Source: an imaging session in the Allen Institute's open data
# An hour of flicker: visual cortex keeps the beat while its timing and its active cells change

A light flashed eight times a second, for an hour, at a mouse. The neurons of its primary visual cortex might have been expected to tire. As a population they did not: they followed the last few thousand flashes at least as strongly as the first few thousand.

Beneath that steady beat, much was moving. Every few minutes the circuit switched between two states, each favouring its own neurons, and in one of them responses came about 5 milliseconds earlier. Over the hour, responses in that state slid about 12 milliseconds later. Some 270 neurons faded while some 240 others, mostly unmoved or suppressed at first, grew to take their place. The same rhythm was carried by different cells, at different moments, depending on when one looked.

## The circuit and the experiment

Visual signals pass from the retina through the thalamus to layer 4 of the cortex, and from there up to layers 2 and 3. Above them lies layer 1, whose sparse neurons are almost all inhibitory. Hour-long flicker, usually at a faster 40 Hz, has been tried in mice as a way to impose a rhythm on this circuit and treat disease, with conflicting results (PMC10408781). What single neurons do during such an hour is therefore worth knowing.

The mouse was a seven-month-old female whose neurons, excitatory and inhibitory alike, made the calcium indicator jGCaMP8s, tethered to ribosomes to keep it in the cell body. The recording covers 2,802 neurons in a column 400 µm wide, at eight depths from 39 to 317 µm. Judged by depth, these run from layer 1 to roughly layer 4. Activity is given as ΔF/F, the percentage by which a cell's fluorescence exceeds its resting level.

Ten minutes without flicker were followed by 60 minutes with it and about six and a half without. The light was on for half of each 125 ms cycle. This schedule is known from stray light that reached the microscope, nearly as bright as a resting cell, which timed the flashes to a fraction of a millisecond and has been subtracted from the cells' signals. The session's log lists films instead, and a screen was running, but the neurons showed no repeatable response to 20 showings of the same film during the flicker, so the mouse probably did not see them. The flicker's brightness and the background lighting are unknown, and no record of running or pupil size was available.

## Half the neurons follow the flashes, each at its own moment

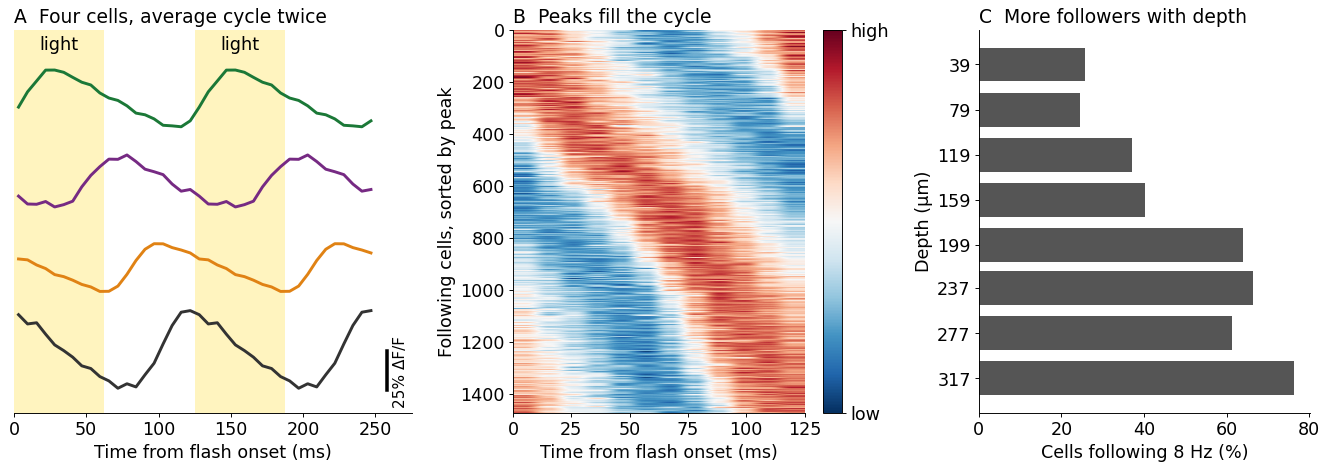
Calcium rose and fell with the flicker in 53% of neurons, against fewer than 0.1% before the flicker began. Each cell was sampled only 9.5 times a second, but over 28,800 flashes those samples trace out the whole cycle. In the clearest cells it is a sawtooth, with a quick rise and a slower decay (panel A). The typical follower swung by 7% ΔF/F from trough to peak, and the strongest by about 50%. Stray light cannot make this shape, because it switches on and off squarely. Even with each cell allowed its own share of stray light, 41% still qualified, and the surrounding tissue's fluorescence did not explain the rhythm either.

The followers did not act in unison. Their peaks covered the entire cycle (panel B, ordered on half the recording and displayed from the other half). The busiest fifth of the cycle held 29% of them and the emptiest 15%. Each cell's average moment was reproducible to about 3 ms, yet close neighbours were hardly more alike than distant cells. When the followers' rhythms are added together, 83% of their amplitude cancels. A recording that pooled these cells would miss most of the rhythm in them.

Following weakened towards the surface, from 76% of cells at 317 µm to 25% at 79 µm (panel C). The deeper four planes used a different detection channel and more laser power, which may exaggerate the step in the middle, but the difference remained among equally noisy cells. Upper cells also tended to peak later, by about 40 ms on average, though the spread at every depth was wide.

Electrode recordings have likewise found that locking to flicker, especially faster flicker, is strongest in the input layer and weaker above it, and attribute this to neurons smoothing their inputs (PMC7617239). The spread of peak times here probably reflects different mixtures of inputs that signal brightening and darkening. The circuit showed no sign of ringing by itself: the rhythm was undetectable in the first two seconds or so after the last flash.

## Flicker and internal state choose which cells are active

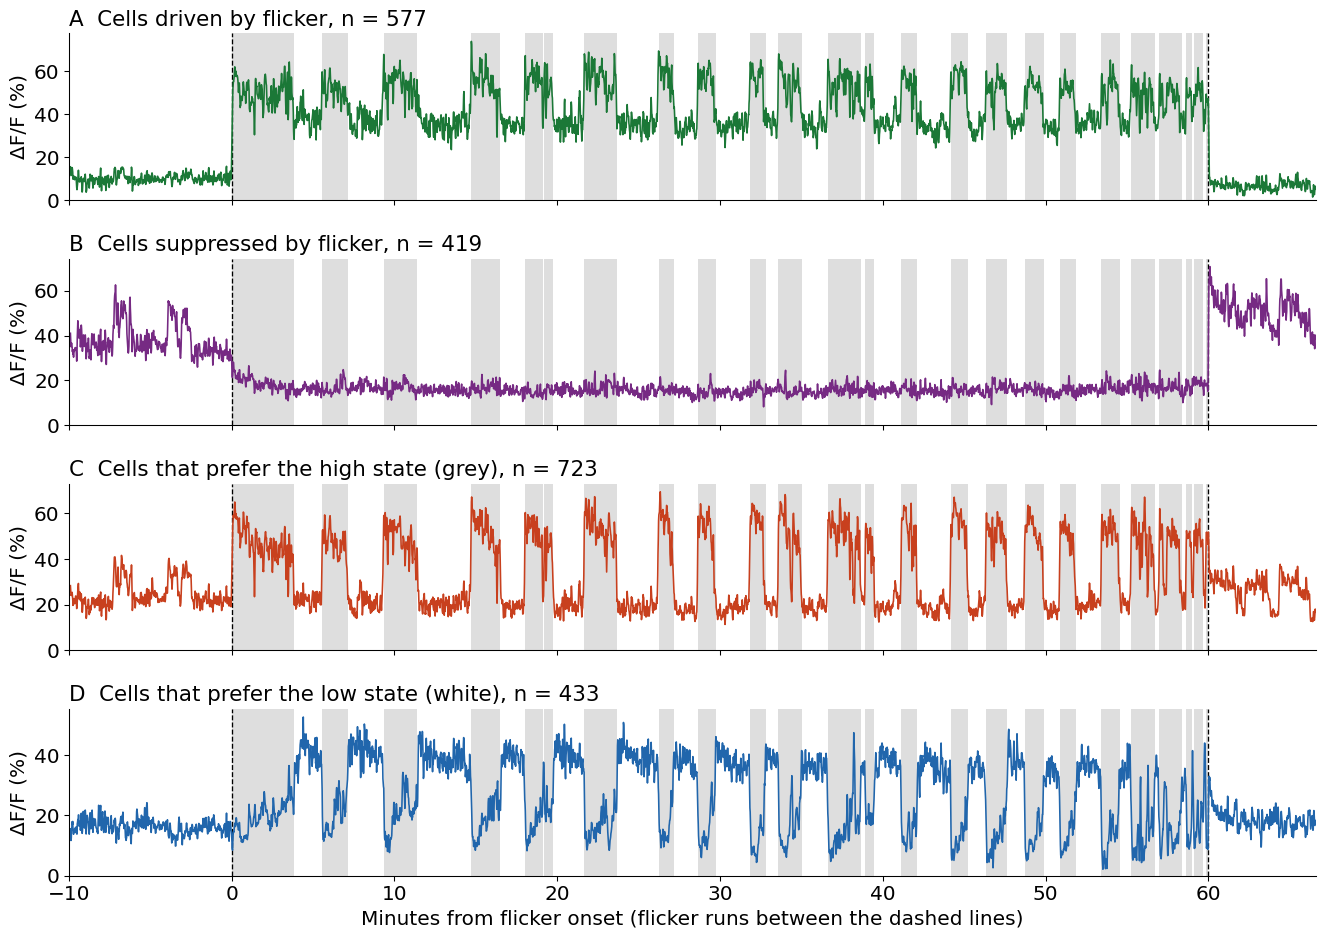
Flicker redistributed activity more than it added to it. Compared with the periods both before and after, within the "high" state described below, 21% of neurons were driven by at least 10 percentage points of ΔF/F and 15% were suppressed by as much. The driven cells went from 11% to about 52% and, as a group, returned to that level all hour, dropping to about 35% in the other state (panel A). The suppressed cells fell from 50% to 18% and recovered as soon as the flashing stopped (panel B).

These figures allow for slow changes in brightness shared with nearly silent cells. With that allowance the average over all cells barely moved: 24% before, 26% during and 22% after. Without it the average fell from 37% to 27% to 22%, and the split is 15% driven and 20% suppressed. The safe conclusion is that the two groups are of similar size and that flicker added little or nothing to the total.

Activity also became steadier. The variance of cells' second-to-second fluctuations fell by about 60% during flicker and largely returned afterwards. One suppressed neuron, at 237 µm, burst to as much as 800% ΔF/F beforehand, never passed about 70% during the hour, and resumed bursting when it ended. The likely mechanism is that sustained input recruits sustained inhibition, so that strongly driven cells win and the rest lose their spontaneous bursts. Inhibition itself was not measured.

The second influence came from within the animal. The population alternated between a high state and a low state, spending about half the hour in each and only 6% of it in between. Across 16 complete cycles, high periods lasted a median of 76 seconds and low periods 96 seconds. Cells that preferred the high state switched on in about 4 seconds and off in about 7. The cycle shortened from about four minutes early on to a little over two. The upper and lower halves of the column, judged separately, agreed on the state 98% of the time.

The high state was more than a general increase in gain. It raised activity in 26% of neurons but lowered it in 15% (panels C and D; 37% and 9% without the brightness allowance). Chance would give about 1%. Cells' preferences were reproducible, with a correlation of 0.99 between the averages of odd and even bouts. The low-state cells are the more surprising group. They were little affected by state before the flicker, and during it they responded mainly in the low state. Among those that followed the flashes, 87% did so more strongly then. The two kinds of cell lay intermingled and changed in opposite directions, which a simple dimming or brightening of the image would not produce.

The high state is very probably arousal, perhaps with running, but that is an inference. Similar episodes occurred before the flicker. The stray light also dipped briefly, by about 3%, at 14 of 17 entries into the state and then rose about 4% above its earlier level, as a change in posture or blood volume might cause. In other work, running recruits several classes of inhibitory neuron in this area, and its effect on excitatory cells depends on whether there is anything to see (PMC5030095). Such inhibition could be what shuts off the low-state cells.

## Response timing moves on two time scales

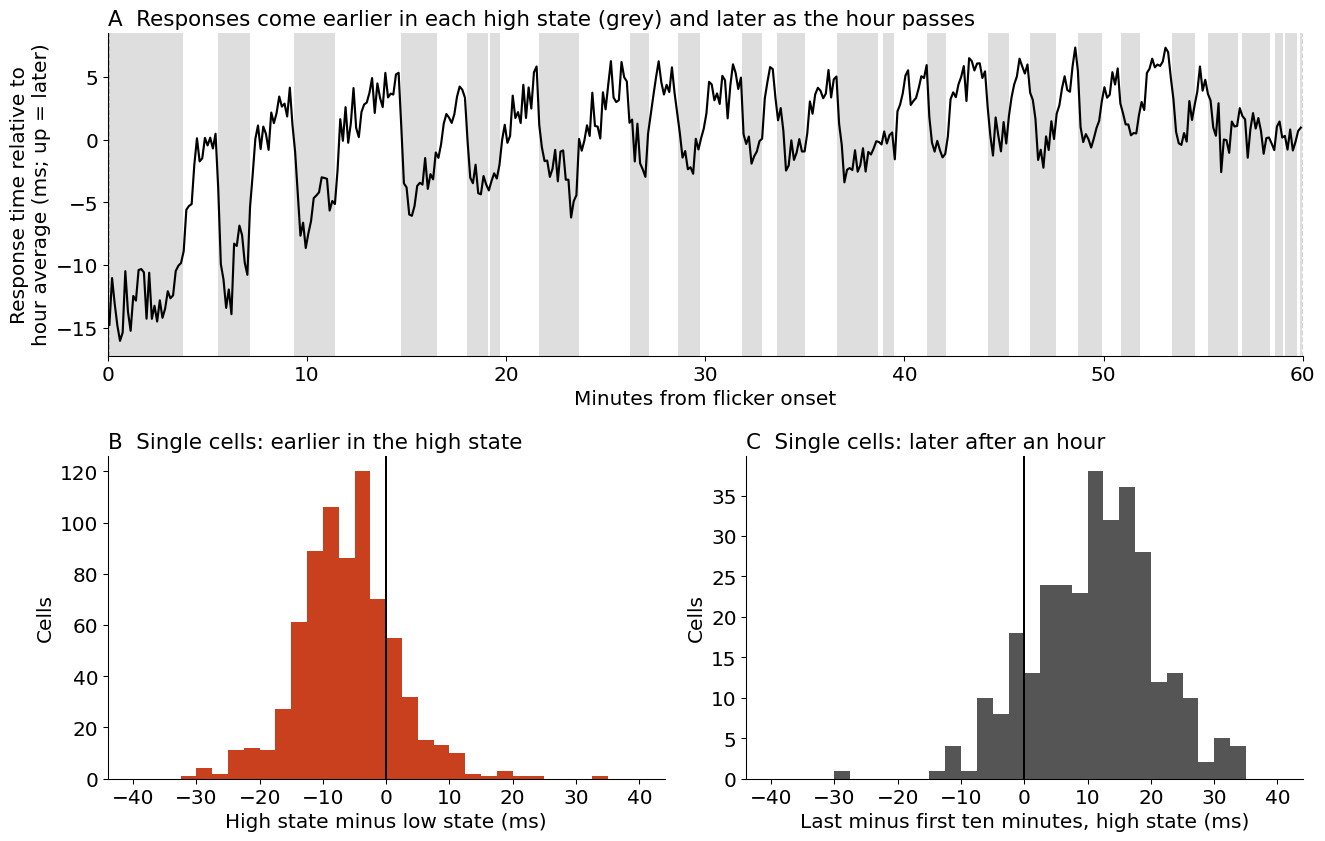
In the high state, neurons answered the flashes earlier. The population led the neighbouring low periods in all 16 bouts, by 5 ms on average (panel A). Among 734 cells with a clear rhythm in both states, 82% were earlier, by a median of 6 ms (panel B). The population's rhythm was also about 16% larger.

The advance did not depend on a cell becoming more active. Cells whose activity rose in the high state advanced by 4 to 5 ms, and cells whose activity fell advanced by 8 ms. This argues against a side effect of calcium level on the indicator. About half of the advance appeared with the switch itself, and the rest built up over the next 30 seconds.

A shift shared by excited and suppressed cells suggests a common cause, perhaps upstream of both. Running is known to strengthen thalamic responses to rapidly changing patterns (PMC6242985), and arousal alters even the output of the retina (PMC7427318). A wider pupil would also admit more light, and retinal responses are faster in brighter light. One guess is that the quick part of the advance is neural and the slow part comes from the pupil.

The second change in timing was a gradual slowing. Within the high state, 86% of 313 measurable cells responded later in the last ten minutes than in the first ten, by a median of 12 ms, a tenth of the cycle (panel C). Within the low state, which first appeared four minutes in, the delay was only 4 ms. Most of the slide took place in the first 25 minutes. The high state's lead shrank accordingly, from nearly 10 ms in the first complete bout to 4 ms in the last.

The stray light's own timing moved by less than 0.1 ms over the same period, so the clock was not at fault. Nor was this a weakening response. Cells whose activity stayed level slowed by the same 12 ms. The overall size of the 8 Hz rhythm grew, by 8% in the high state and 24% in the low state, though the stray light also brightened by about a tenth, so the flashes themselves may have strengthened. The hour brought delay, with no overall loss of amplitude. Slow adaptation in the retina, thalamus or cortex could do that. So could a pupil that opened less with each bout as the mouse grew used to the light, which would also explain why the high state changed most. This session cannot separate these causes.

## Slow handovers, and what remains afterwards

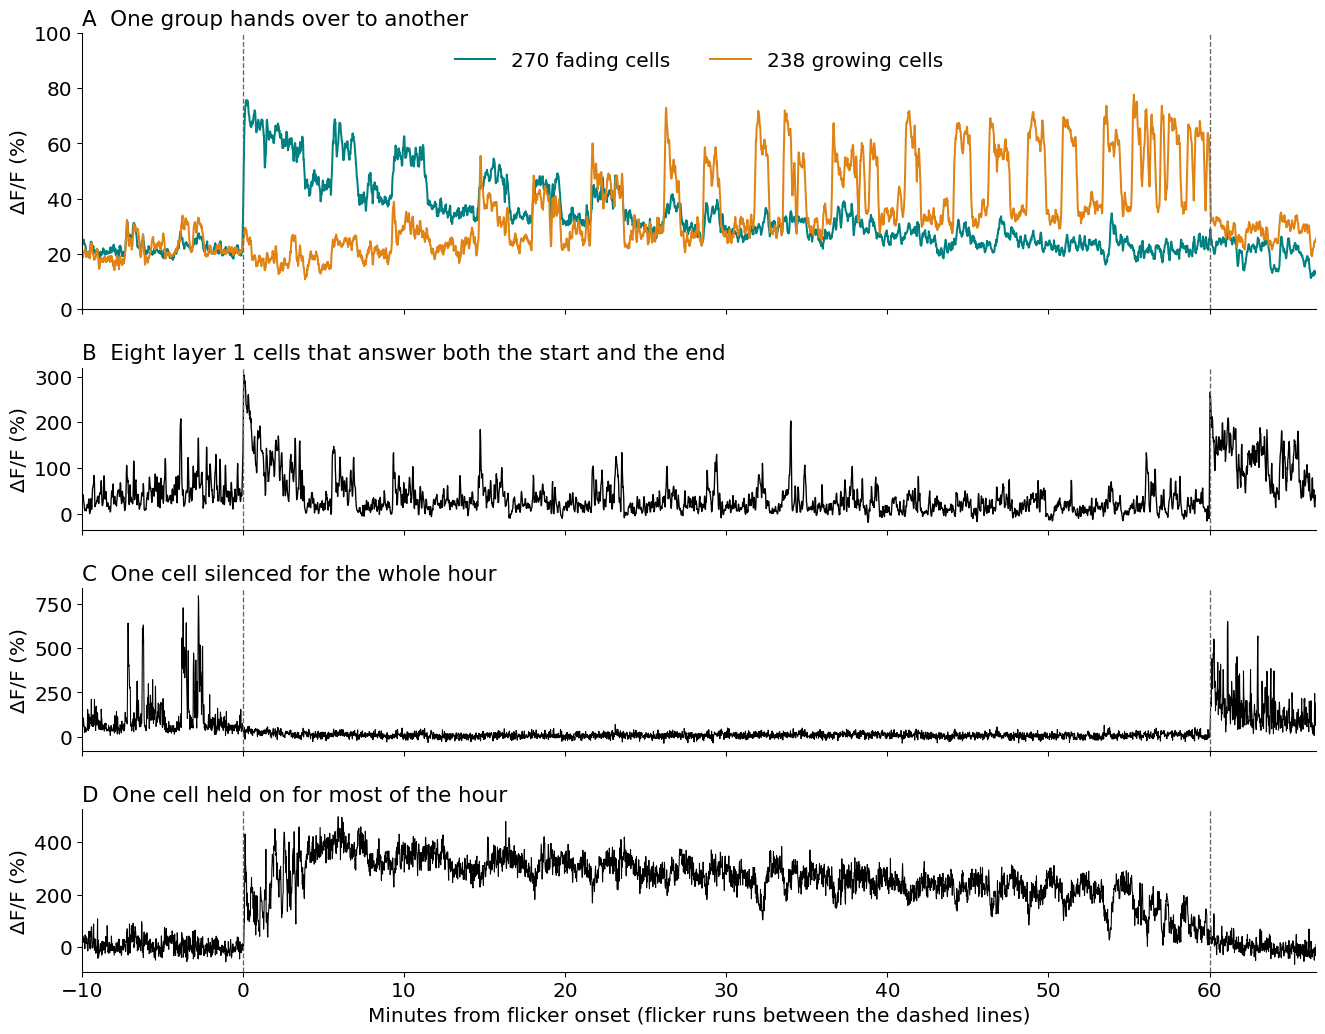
Individual neurons did fade, but others grew. Between the first and last ten minutes, within the high state, 270 cells (10%) lost at least 20 percentage points of ΔF/F and 238 (8%) gained as much. The fading group fell from 63% to 22%, and the growing group rose from 23% to 65%. They crossed at about 20 minutes (panel A). The average over all cells went from 26% to 25%. Without the brightness allowance the exchange is less even, with about 460 cells fading, 190 growing and the average falling from 33% to 26%. Of the most active tenth of neurons at the start, only 55% were still in that tenth at the end.

The handover was gradual and orderly. Through the middle 40 minutes, which played no part in choosing the groups, 98% of fading cells kept falling and 94% of growing cells kept rising. The growing cells' 8 Hz rhythm doubled, and their added activity appeared mostly in the high state. A drifting microscope is an unlikely explanation. The focus ended within 1.5 µm of where it began, and when the flicker stopped both groups were back near their original levels.

Over seconds, neurons in this area are known to divide into those that depress and those that sensitize, according to which inhibitory cells dominate their input (PMC8873261). Here a similar division unfolded over tens of minutes. The two groups tended to peak about 45 ms apart in the cycle, with wide overlap, and about four in ten growing cells had at first been suppressed by the flicker. A plausible guess is that the groups draw on different inputs, and that the growing cells are released from inhibition as the fading pathway weakens. A gradual change in how much light entered the eye could also shift the balance.

When the flicker ended, the circuit did not simply return to where it had begun. In the high state, 10% of neurons were now at least 20 points more active than before the flicker, and 13% were that much less active (4% and 40% without the brightness allowance). With or without the allowance, the pattern of activity across cells correlated at only about 0.56 with the earlier one, whereas the two halves of either flicker-free period correlated at about 0.9. These groups moved to their new levels within seconds of the last flash and were still displaced six minutes later, though the raised group had lost about a third of its excess.

The obvious explanation, that hard-worked cells were exhausted and suppressed cells rebounded, failed. Once a cell's original level was known, its activity during flicker explained almost nothing more about its later level: about 0.1% of the variance. Growing and fading cells ended up much like other cells that had started at the same level. The after-effect may instead be inherited from the eye, since a retina adapted to an hour of flashes would report the same surroundings differently. With no flicker-free control session, ordinary change over an hour may also contribute, and nothing here demonstrates lasting plasticity.

The most unusual cells sat in layer 1. Elsewhere in the column, cells excited by the start of flicker tended to quieten at its end. But eight of the 62 layer 1 cells rose by more than 50 points at both events (panel B). Only 11 of the 2,740 deeper cells did so, making the behaviour about 30 times more common in layer 1, or ten times when each cell is judged against its own variability. The eight reached roughly 300% ΔF/F within ten seconds of the first flash, fell to half that within a minute, and spent most of the hour near 25%. When the flashing stopped they surged again, averaging about 170% over the next half minute, and remained raised for minutes. Nearly all also preferred the high state, though routine entries into it moved them much less.

These neurons may report that conditions have changed, in either direction, or they may simply track strong arousal, since the first flashes also threw the circuit into the high state. One onset and one offset cannot decide. In auditory cortex, layer 1 interneurons receive long-range input and can impose prolonged inhibition on the dendrites of pyramidal cells (PMC6226614), so either signal could affect the whole column.

Two cells at 237 µm mark the opposite extreme, in which the response lasts. One is the neuron silenced for the full hour (panel C). The other, nearly silent beforehand, stayed above 100% ΔF/F for more than 99% of a 50-minute stretch (panel D). It followed the flashes, so its plateau probably reflects sustained firing, but it had sunk from about 390% to 85% before the flashing stopped.

## What this session shows

In this one column of one mouse, the population's rhythm held its strength through an hour of flicker. The identity of the active cells and the timing of their responses did not hold. Both changed with internal state and over the course of the hour. Those measurements stand without any behavioural record. Identifying the state as arousal is a likely interpretation, and the roles proposed for inhibition, the pupil and the retina are hypotheses. Repeating the hour with the pupil held open and running recorded would show how much of the change belongs to the pupil and how much to the neurons.

